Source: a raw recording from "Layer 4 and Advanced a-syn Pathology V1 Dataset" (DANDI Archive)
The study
Alpha-synuclein preformed fibrils, which seed Lewy-like aggregates, were injected into mouse primary visual cortex (V1), and neuronal calcium was imaged there in vivo months later. The collection covers layer 4 (Scnn1a-Cre:GCaMP8s mice, 3-6 months after injection) and advanced pathology (Thy1-jRGECO1a mice, 11-13 months).

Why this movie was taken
It is one recording of many, a spontaneous activity run in live Scnn1a-Cre:GCaMP8s mouse 1270, 5 months after injection; the file does not say whether this mouse got fibrils or was a control. Two-photon imaging of GCaMP8s, a calcium indicator targeted mainly to layer 4 excitatory neurons; it brightens when they fire and does not label aggregates. Left: fluorescence at fixed contrast. Right: same field, rise above each pixel's 30th percentile in this clip (dF/F, black 0%, white +89%); fine speckle is noise, embossed edges are tissue motion. Raw rate 10 Hz, 4 frames averaged, so 0.4 s per frame; 59.6 s excerpt (raw frames 275-874 of 3000). Rigidly aligned (largest shift 5 px), downsized and smoothed; bleaching not corrected. Averaging blurs fast events. Scale not recorded; view may be rotated or mirrored. The excerpt was not chosen for its content and may be uneventful.

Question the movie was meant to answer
Without a programmed visual stimulus, which cells in this V1 field change in calcium signal, when, and are any changes shared between cells?

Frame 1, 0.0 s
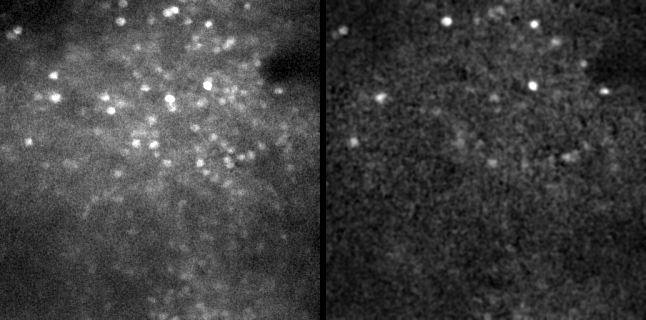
Layer 4 excitatory neurons form the main thalamic input stage of mouse V1: they combine drive from the visual thalamus with recurrent input from neighbours and pass it largely to layer 2/3. When one fires, voltage-gated channels admit calcium, which GCaMP8s reports as a rise that outlasts the spikes. Without a programmed stimulus, activity can still come from ongoing thalamic drive, local recurrence and behavioural state. In other work, alpha-synuclein fibrils recruit the native protein into aggregates that can disturb synapses and excitability; here neither the treatment nor any aggregate is visible, so only activity can be read.

The network begins in a sparse state. Dozens of somata are visible over diffuse signal, probably neuropil plus out-of-focus cells, yet only around eight scattered neurons stand clearly above their own baseline, with several others weakly raised. Many cells bright in raw fluorescence are dim in dF/F, so their brightness probably reflects indicator level or steady resting calcium rather than a current transient. In the close-up, one soma is strongly elevated while a few neighbours and a hazy patch are only faintly raised. The dark gap beside the labelled cells is probably a blood vessel or its shadow. One frame cannot show whether the active cells began firing together or are at different stages of separate decays.

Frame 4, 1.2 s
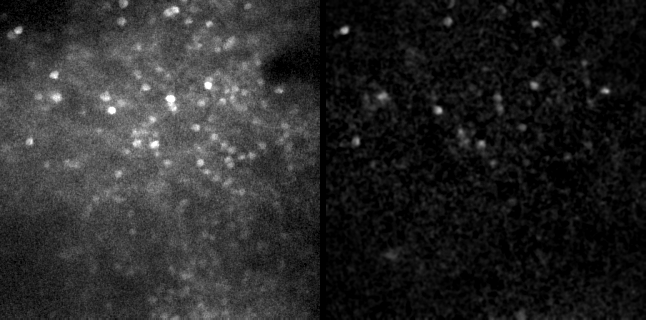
The active set is turning over, which settles the earlier uncertainty: these layer 4 neurons are at different stages of separate transients. Three of the strongest starters, including the soma dominating the close-up, fade over about a second, as expected when firing slows or stops and calcium is pumped out and unbinds from GCaMP8s. Meanwhile, another neuron switches on by 0.4 s, and one of a pair near the field's edge climbs until 0.8 s. Within the central cluster, a soma beside the hazy patch becomes distinct only by 0.8-1.2 s. A few other cells stay raised, suggesting continued firing or slower decay.

Beneath this staggered activity, the diffuse signal falls almost field-wide, most sharply after 0.8 s. This probably reflects a shared drop in neuropil and out-of-focus activity, perhaps as common thalamic or state-related drive wanes. A small focus or illumination change could contribute, so the fall is not proof of synchronous silencing.

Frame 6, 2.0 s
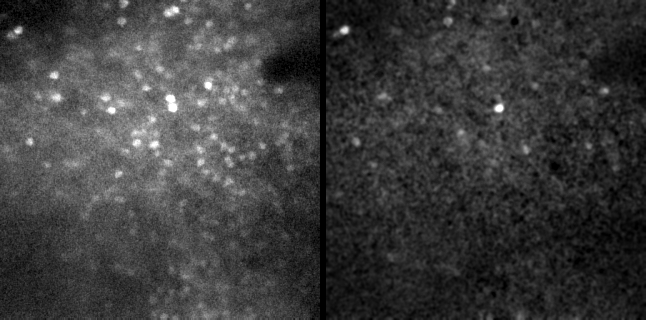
A single layer 4 neuron now fires strongly while most of the earlier active set winds down. This soma, the lower of two touching cells near the field centre, is barely raised at 1.2 s, clearer at 1.6 s and the strongest local signal by 2.0 s. The climb across successive 0.4 s averages suggests repeated spiking, with calcium arriving faster than it is cleared. Its partner, bright in raw fluorescence, stays only weakly above baseline, so the event is not shared by this pair. Several other neurons fade, though one near the field's edge stays high, probably through continued firing. Two weaker somata emerge separately.

The diffuse signal rebounds at 2.0 s by about 11-14% in nearly every part of the tissue, showing that the earlier fall was brief. In other work, neuropil activity in V1 is coherent over at least 200 micrometres [PMC5519560], so shared neuropil drive is a plausible source. The dark vessel-like gap also brightens somewhat in raw fluorescence, however, so scattered light, a small illumination change or defocus could contribute. A few cell-sized spots drop below baseline, which points to slight tissue movement.

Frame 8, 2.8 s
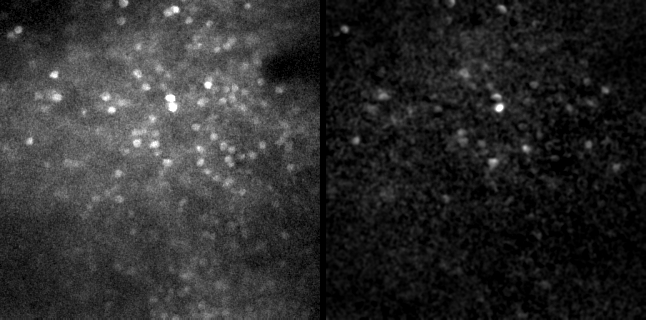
The active set broadens from one dominant neuron to several modestly active ones. The lower soma of the central pair stays near the display ceiling throughout, so continued spiking or slow calcium clearance is likely, although saturation hides any further rise or early decay. By 2.4 s, a soma below the pair has switched on, and it persists at 2.8 s; two adjacent somata in the central cluster are clearest at 2.4 s and then weaken. Another neuron strengthens by 2.8 s while the previously strong edge cell fades. These overlapping but unequal time courses suggest loosely shared drive, not a synchronous burst.

The touching partner now shows a crescent along its far side. That shape probably includes slight displacement, so it is not secure evidence that the partner has joined in.

The diffuse signal falls field-wide by 2.8 s while individual somata remain raised, probably as neuropil activity subsides. However, the cell-sized dark spots of 2.0 s also largely disappear, so a small focus change may contribute.

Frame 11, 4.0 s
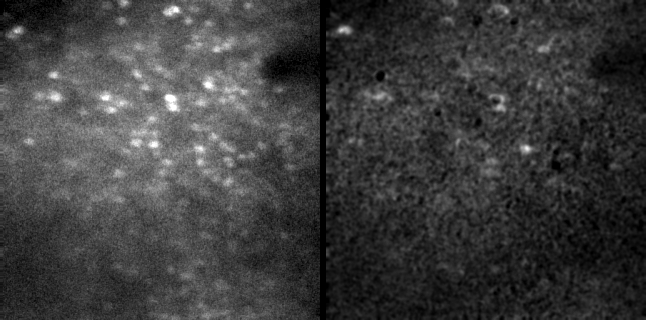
The dominant neuron stays strongly active while the layer 4 population around it briefly quiets and then brightens diffusely. The lower soma of the central pair slips only from the display ceiling to roughly 70% above baseline at 3.2-3.6 s, so its firing has probably eased rather than stopped. It looks dimmer at 4.0 s, but its image is smeared in that frame, so that drop is not secure evidence of calcium clearance. A neuron down and to one side of the pair follows its own course, dipping at 3.2 s and strengthening again by 3.6 s, probably with renewed spiking. It stays bright at 4.0 s.

The diffuse signal is lowest at 3.2 s and rises across the tissue by 4.0 s, consistent with shared neuropil drive. At the same moment the field shifts sideways and somata smear and acquire dark centres or rims: the partner's ring is not activity, and dark spots are not silenced cells. The mouse may be moving, and in other work movement and arousal raise V1 activity [PMC6562203], but the raw signal of the vessel-like gap rises too, so displacement, defocus or scattered light could contribute to this brightening.

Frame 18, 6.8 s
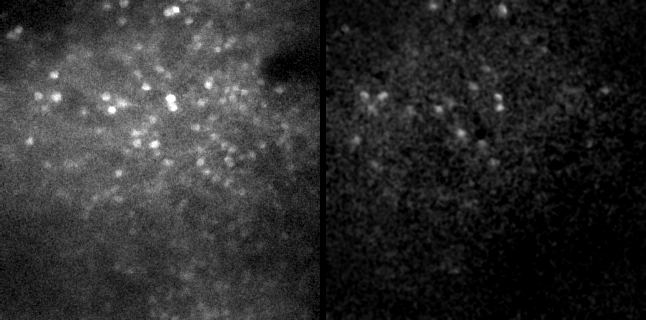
A small group of layer 4 neurons now fires in overlapping fashion, the clearest shared activity so far. The lower soma of the central pair is back near the display ceiling from 4.4-4.8 s. A neuron on the far side of the central cluster and one just below the vessel-like gap are only moderately raised at 4.4 s and clear by 4.8 s, and a fourth at the field's edge, above the pair, brightens over the same frames and is among the strongest signals. All four remain strong through 6.0 s, probably with sustained spiking. They are widely separated, which fits common thalamic or state-related drive, though chance overlap remains possible. Others follow separate courses: the neuron prominent at 4.0 s fades, while a central-cluster soma strengthens by 6.0 s and stays raised.

At 6.4 s somata smear as the tissue moves. They are sharp again at 6.8 s, but the group is much weaker and the diffuse signal low, so firing has probably declined. A residual focus shift could contribute, especially where the cell-sized dark spot persists. This movement brings dimming, weakening the suggested link between movement and diffuse activation.

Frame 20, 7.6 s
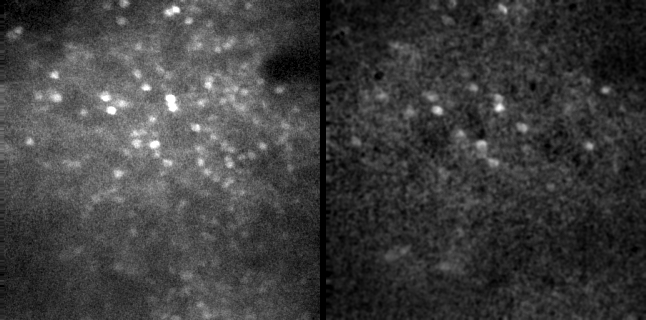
Layer 4 activity recovers abruptly after a further quiet 0.4 s. At 7.2 s the diffuse signal is still low; by 7.6 s it rises by about a tenth across the tissue, as expected if neuropil and out-of-focus cells share renewed drive, although the vessel-like gap also brightens slightly in raw fluorescence, so an optical contribution is possible. The lower soma of the central pair, the neuron just below the gap and the one on the far side of the central cluster, three members of the recent group, brighten again together at 7.6 s. Their joint return strengthens the case for common input. Two somata between and beyond the pair and the gap also emerge, one previously near baseline, and both brighten in raw fluorescence, so new spiking is likely.

The recruitment is selective: a small group far to the other side of the central cluster, raised at 6.8 s, fades by 7.2 s and does not recover to that level. Common thalamic or state-related input may therefore engage only part of the network. Tissue displacement still complicates this: one brightened soma borders a dark spot, so part of its apparent rise is probably movement.

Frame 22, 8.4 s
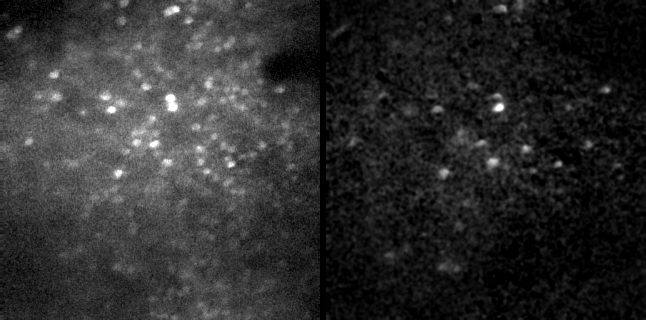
The layer 4 network hands activity to a partly new set of neurons. As the two somata that emerged at 7.6 s fade by 8.0 s, three others rise below the central pair: one directly beneath it, one farther out on the side away from the vessel-like gap and one farther out on the gap side. The two outer ones also brighten in raw fluorescence, supporting new spiking. They peak or nearly peak in the same 0.4 s average but do not share a duration: the gap-side cell has lost almost half of its signal by 8.4 s, though it stays raised, while the other two persist strongly. The lower soma of the pair reaches the display ceiling by 8.0 s and stays there, and a soma beneath it strengthens, both probably firing repeatedly. The neuron just below the gap peaks at 8.0 s and then weakens.

The diffuse signal falls, most sharply by 8.4 s, so broad neuropil drive has probably waned while selected cells remain active. Somata are flattened at 8.4 s, so movement or defocus may exaggerate the dimming and explains the partner's crescent.

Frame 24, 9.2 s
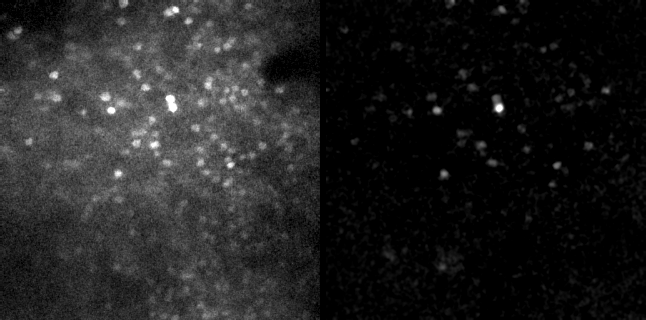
Shared drive to layer 4 keeps ebbing while a few neurons hold their calcium. The diffuse signal falls at 8.8 s and again, to very low levels, by 9.2 s, yet somata regain round, sharp outlines. Defocus is therefore a less likely cause than it seemed at 8.4 s, and a real decline in neuropil and out-of-focus activity is more likely.

The lower soma of the central pair stays at the display ceiling, probably through continued spiking. A neuron to one side of the pair, away from the vessel-like gap, strengthens at 8.8 s and remains clear at 9.2 s, also brighter in raw fluorescence, although its earlier flattening may exaggerate the rise. The prominent recruit below the pair instead fades over both steps, as expected when clearance outpaces calcium entry.

The partner's crescent has become a dim, filled disc, so modest activity there is now plausible, though light from its saturated neighbour could contribute.

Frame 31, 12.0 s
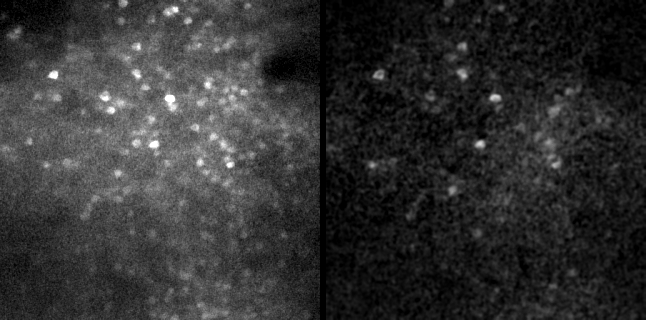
The first active set lets go, and the touching pair near the field centre swaps activity, so these two adjacent layer 4 neurons are not firing in lockstep. Many cells active over the first nine seconds, including several far from the pair, lose their signal by 11-12 s. The lower soma of the pair stays very bright through 10.0 s, then fades over the next one to two seconds, as expected when spiking slows and calcium is cleared. Its partner strengthens at 10.4 s and outlasts it, remaining bright at 12.0 s. Spillover from the lower cell therefore cannot explain this rise, and real spiking is likely, although its flattened outline makes its size unreliable.

A soma below the pair emerges by 11.2 s and is strong by 11.6 s, and a distant neuron on the side away from the vessel-like gap joins at 11.6-12.0 s. Both also brighten in raw fluorescence, but nearby dark spots or rims suggest displacement adds to the signal.

The diffuse signal jumps at 10.0 s, partly subsides, then rises again by 12.0 s, most around the cluster below the gap. That unevenness probably reflects locally stronger neuropil or out-of-focus activity, with defocus a possible contributor.

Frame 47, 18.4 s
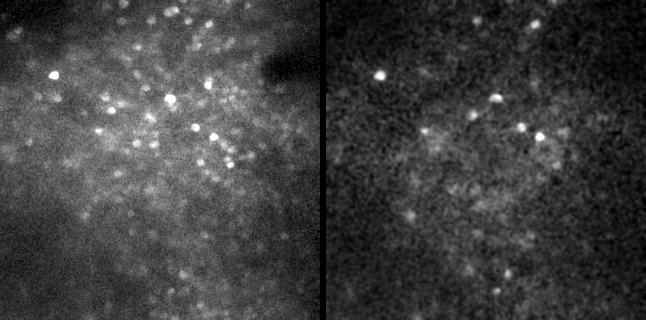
Layer 4 recruits a broad new set of neurons and holds it for seconds. About twenty somata spread over the field, only three of them prominent over the first ten seconds, are raised on average from 13.6 s onward. Most switch on between 11 and 14 s, and a few join at about 17 s. Such staggered but overlapping onsets fit common thalamic or state-related drive sustained by local recurrence. The field scarcely shifts sideways in this interval, so displacement does not explain them.

Single cells still differ. The soma below the central pair loses its signal by 14.0 s, while two near neighbours between the pair and the cluster below the vessel-like gap switch on. The one nearer the pair is clear at 13.2 s, at the ceiling around 15.2-16.4 s and slightly lower by 18.4 s. Its neighbour peaks at 14.0 s, weakens, then recovers by 17.2 s. A distant neuron on the side away from the gap becomes a filled, bright soma by 14.0 s and stays high. The partner cell fades by 15.2 s and rebounds by 18.4 s, when a soma near the field's edge also strengthens.

The diffuse signal rises and falls repeatedly and is broadly high at 18.4 s. Strong somata persist through its low phases, so single-cell firing is partly independent of the probable shared neuropil drive.

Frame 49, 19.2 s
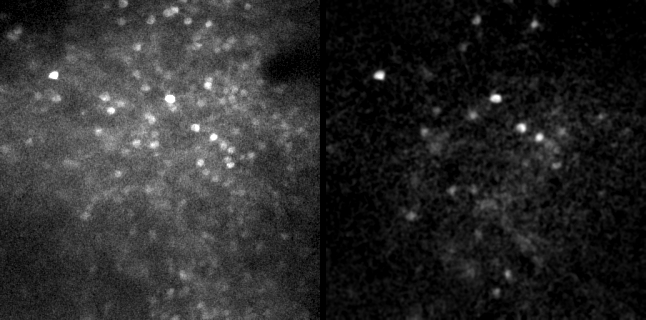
The shared, diffuse component of layer 4 activity drops while much of the recently recruited set keeps its calcium high. The background falls by about 7% of its level at 18.8 s and again by 19.2 s, probably as neuropil and out-of-focus cells lose common drive. Small somata and a thin, curved neurite-like process also look crisper in raw fluorescence, so reduced haze or a slight focus shift may contribute.

The distant neuron away from the vessel-like gap, the central pair's partner and the two neighbours below the pair all stay strong, probably through continued spiking, and many dimmer members of the same set also remain raised. Of the two neighbours, the one farther from the pair weakens slightly by 19.2 s while the nearer holds, again showing unequal time courses. The partner keeps its flattened outline but stays bright, so its activity is secure even though its size is not. The soma near the field's edge and one beside the pair fade, as expected when firing slows. Two somata farther below were already raised before the background fell, so they are continuing members and not new recruits.

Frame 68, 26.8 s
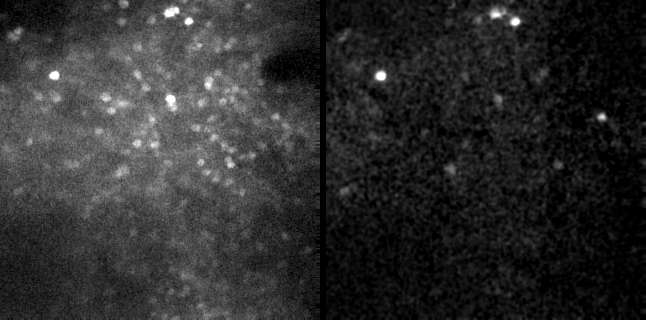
The layer 4 network lets its long-lasting active set lapse largely together, then activates a smaller mix of returning and new neurons. Most members fall to half or less between 21 and 24 s. Of the two neighbours below the central pair, the farther fades by 21.6 s while the nearer stays strong until then and drops by 23.2 s. The pair's partner declines to near baseline by 24.4 s, as expected when spiking slows and calcium is cleared. The distant neuron away from the vessel-like gap dips at 21.6 s, then returns to the display ceiling by 22.8 s and holds, so it probably resumed firing.

A cell pair near the field's corner, beyond that neuron, rises briefly around 23.2 s. At 26.4 s three neighbouring somata near another edge and a neuron a little farther below the gap than the one active in the first ten seconds all brighten within one 0.4 s average, and they are strong by 26.8 s, in raw fluorescence too. Two of the four had also been active at 13-18 s. Their joint onset across a wide distance favours common input over purely local recurrence.

The diffuse signal rises at 20.4 s, including a streak that may be a neurite or out-of-focus neuropil, and collapses by 21.6 s. It stays modest at 26.8 s, so this recruitment needs no strong field-wide activation.

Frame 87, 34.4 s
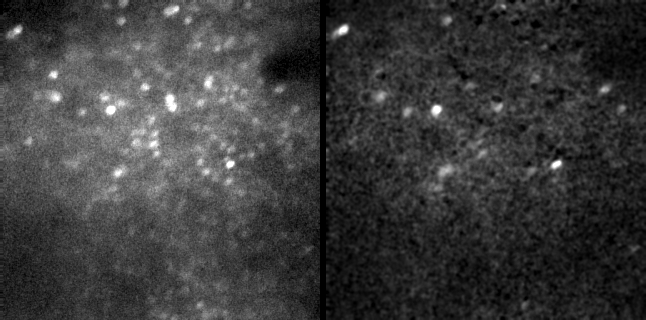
Layer 4 activity passes from the distant neuron and edge trio to a cell pair near the field's corner, and then part of the earliest active set returns. The trio fades unevenly, its last strong member weakening after 28.0 s, while the distant neuron drops sharply by 29.2 s, consistent with less spiking and calcium clearance. The corner pair rises over 28.0-28.4 s; one member leads at 30.4 s, and the pair stays mostly high to 34.4 s, probably with sustained firing. Near the distant neuron, one soma is raised at 28.0-30.4 s and a separate neighbour over 31-34 s.

From about 31.6 s the pattern of active somata resembles that of the first ten seconds more than chance allows. By 34.4 s the soma between the distant neuron and the central pair is very bright, and the neuron just below the vessel-like gap is raised with it, two cells that fired together at 4.8 s; one in the cluster below the gap also becomes very bright. A recurring co-active group fits shared input or preferential connections. The tissue shifts sideways in both periods, so behavioural state or a small plane change could contribute. Diffuse signal rises, but dark spots and rims show displacement, so neither the partner's dark spot nor the crescent beneath it is secure evidence of activity change.

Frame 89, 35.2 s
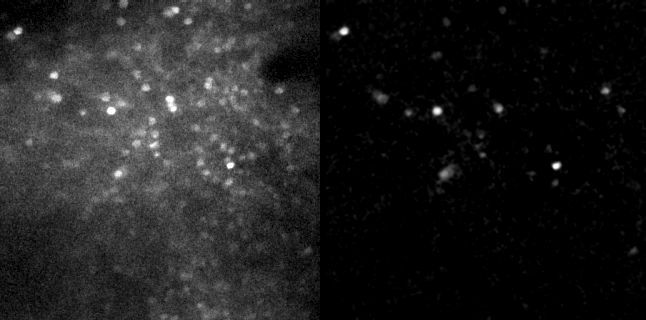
Layer 4 loses its shared, diffuse activation while a few neurons keep their calcium high. The background eases by 34.8 s and collapses by 35.2 s, probably as neuropil and out-of-focus cells lose common drive. The fall is abrupt, and somata sharpen as the earlier displacement resolves, so refocusing may deepen it.

The two recent recruits, one between the distant neuron and the central pair and the other in the cluster below the vessel-like gap, stay very bright through the fall, so their calcium is local and probably sustained by continued spiking. The corner pair divides: one member remains strong while the other is much dimmer by 35.2 s, although the earlier smear may have blended them.

The crescent at 34.4 s fills into a round lower soma of the central pair by 34.8 s and persists, so real activity there is now likely, while its partner's dark spot vanishes, consistent with displacement. A hazy patch below the pair also outlasts the background, perhaps an active out-of-focus cell.

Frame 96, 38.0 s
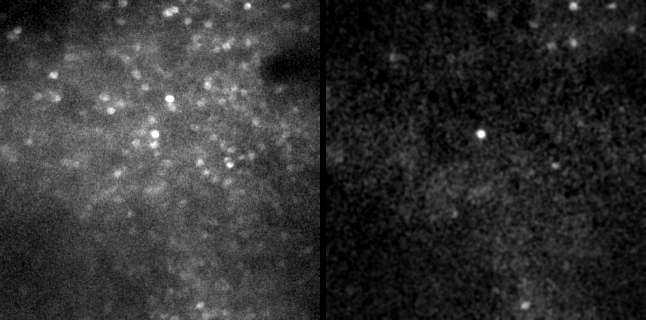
The layer 4 network falls to one of its quietest states, then one neuron starts firing strongly before broader drive returns. The earlier set, including the corner cell, the lower soma of the central pair, the hazy patch and the two strong recruits, fades together through 35.6 and 36.0 s. Calcium clearance probably outpaces entry as spiking drops. The recruit in the cluster below the vessel-like gap fades most slowly.

A soma below the central pair is faint at 36.0 s, clear by 36.8 s and at the display ceiling by 37.6-38.0 s, with a matching raw rise, so it is probably spiking repeatedly. Several small somata above the gap emerge from 37.2 s within a locally brighter haze, perhaps sharing input, and one near the opposite edge joins by 38.0 s.

The diffuse signal rises at 36.8 s, eases at 37.2 s and climbs field-wide by 38.0 s. The tissue scarcely shifts sideways during these swings and somata stay sharp, so lateral movement is not needed to produce them and a shared neuropil drive is more plausible, though a small depth or illumination change remains possible.

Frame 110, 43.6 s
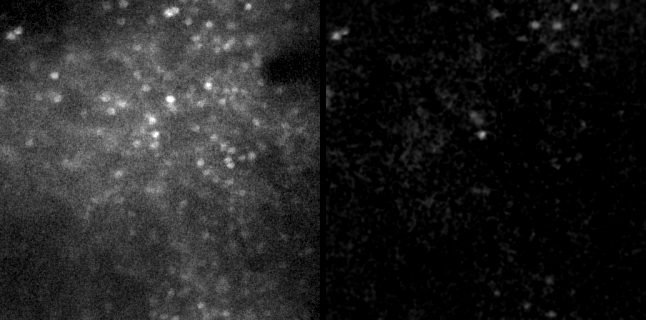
Layer 4 passes activity from one strongly firing neuron to a broad, moderate set, then loses most of its shared drive. Seventeen somata are raised on average over 39.2-42.4 s, none of them prominent over the first ten seconds, and many lie toward opposite margins of the field. Most switch on between 38 and 40 s and fade by 42-44 s, which fits common input reaching a distributed group. Two of them above the vessel-like gap are clear by 40.0 s; one stays strong through 42.8 s and both weaken by 43.6 s.

The soma below the central pair holds near the display ceiling through 38.8 s, is clearly dimmer by 40.0 s and weak by 42.4 s, then rebounds at 43.6 s, probably with renewed spiking. A hazy patch between it and the central pair rises by 41.6 s, in raw fluorescence too, probably from a partly out-of-focus cell. At 42.8 s both members of the corner pair light up from baseline within one 0.4 s average, then dim, one more slowly. This adds to their earlier joint episodes and makes common input or coupling more plausible than chance, although they touch and their light can mix.

The diffuse signal persists until 42.8 s and falls by about a tenth by 43.6 s, probably as neuropil drive wanes. Somata remain distinct, so gross defocus is unlikely, though a small depth shift could contribute.

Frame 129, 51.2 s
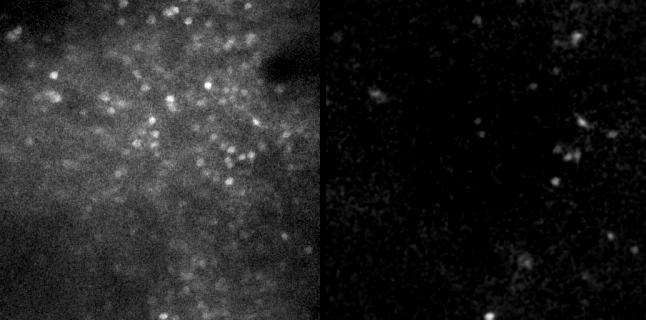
Layer 4 activity moves from the central cells and field margins to a group on the vessel-like gap's side, which stays active through a trough in diffuse drive. The soma below the central pair fades to a weak signal by 47.2 s as calcium clears. Meanwhile, one cluster neuron below the gap and another just beyond it switch on by 46.0 s, and a touching neighbour joins by 47.2 s. All three stay strong through 50.0 s, in raw fluorescence too, then weaken together by 51.2 s. Eight further somata, nearly all on the same side, share much of this period. Similar timing within one region suggests local recurrence or shared thalamic input, although onsets are staggered.

A neuron between the central pair and the gap is active from 47.2 to 50.4 s, while one at the field's far edge stays bright from 47.2 s onward. By 51.2 s, an elongated cell below the gap lights up, probably with new spiking. The corner pair declines gradually, largely gone by 50.0 s.

The diffuse signal is raised at 47.2 s, drops by about 12% at 47.6-48.0 s, recovers by 50.4 s and is low again at 51.2 s. The cluster trio holds its signal through the first drop and weakens with the second, so single-cell firing is only partly tied to the probable neuropil drive.

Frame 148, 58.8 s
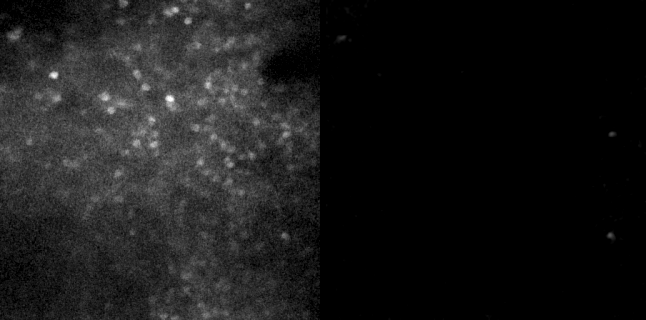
Layer 4 makes one more brief, partly shared recruitment and then falls to its sparsest somatic state of the clip. The cluster trio fades first, while the elongated cell below the vessel-like gap peaks near 51.6 s and lingers. A neuron farther toward the edge switches on at 51.6 s and is still bright at 53.6 s. One of the corner pair also brightens at 52.4 s, peaks at 52.8 s, then weakens.

At 53.2 s a soma between the distant neuron and the central pair, another above it and one near the field's edge brighten within one 0.4 s average, and the first is very bright by 53.6 s, in raw fluorescence too. Their joint onset suggests common input. Local haze around the central cells suggests regional neuropil drive rather than field-wide activation. Most of this signal is gone by 55.2 s, probably as spiking stops and calcium clears.

A diffuse rise of about a tenth at 57.6 s recruits few somata, and by 58.8 s only two gap-side neurons remain clear. The diffuse signal is then at its lowest raw level, but it has also drifted down by about 15% over the minute. With that decline removed, this low only matches those near 9.6 and 35.6 s, so the loss of somatic activity is firmer than an exceptional loss of neuropil drive. Somata stay sharp, arguing against gross defocus.

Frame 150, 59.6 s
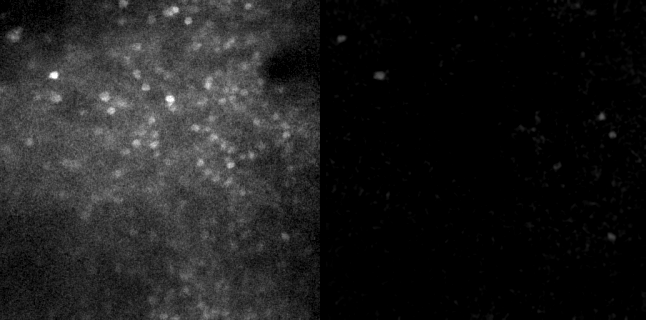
Layer 4 begins a modest recovery from its sparsest state, as diffuse signal returns across the tissue and a few separate neurons reappear without a somatic burst. The distant neuron away from the vessel-like gap, near baseline at 58.8 s, is slightly raised at 59.2 s and clearer by 59.6 s. A soma beside one of the two remaining gap-side neurons follows a similar course, and a cluster cell below the gap is only faintly raised at the end. Both of the first two had been weakly raised a second earlier, so their return may combine a few new spikes with the general brightening. A corner cell, already faintly active at 58.8 s, peaks at 59.2 s and then slips back.

The diffuse signal rises by about 10-13% throughout the field at 59.2 s, as large a step as several earlier rebounds, and recedes only slightly by 59.6 s, most on the distant neuron's side. It looks faint in dF/F because it starts from below baseline. Shared neuropil drive has therefore probably returned, though an optical contribution cannot be excluded. The central pair stays bright in raw fluorescence yet near baseline in dF/F. Across the clip, sharing is partial: diffuse fluctuations overlie a succession of co-active sets. Without treatment identity, this pattern cannot be tied to alpha-synuclein pathology.

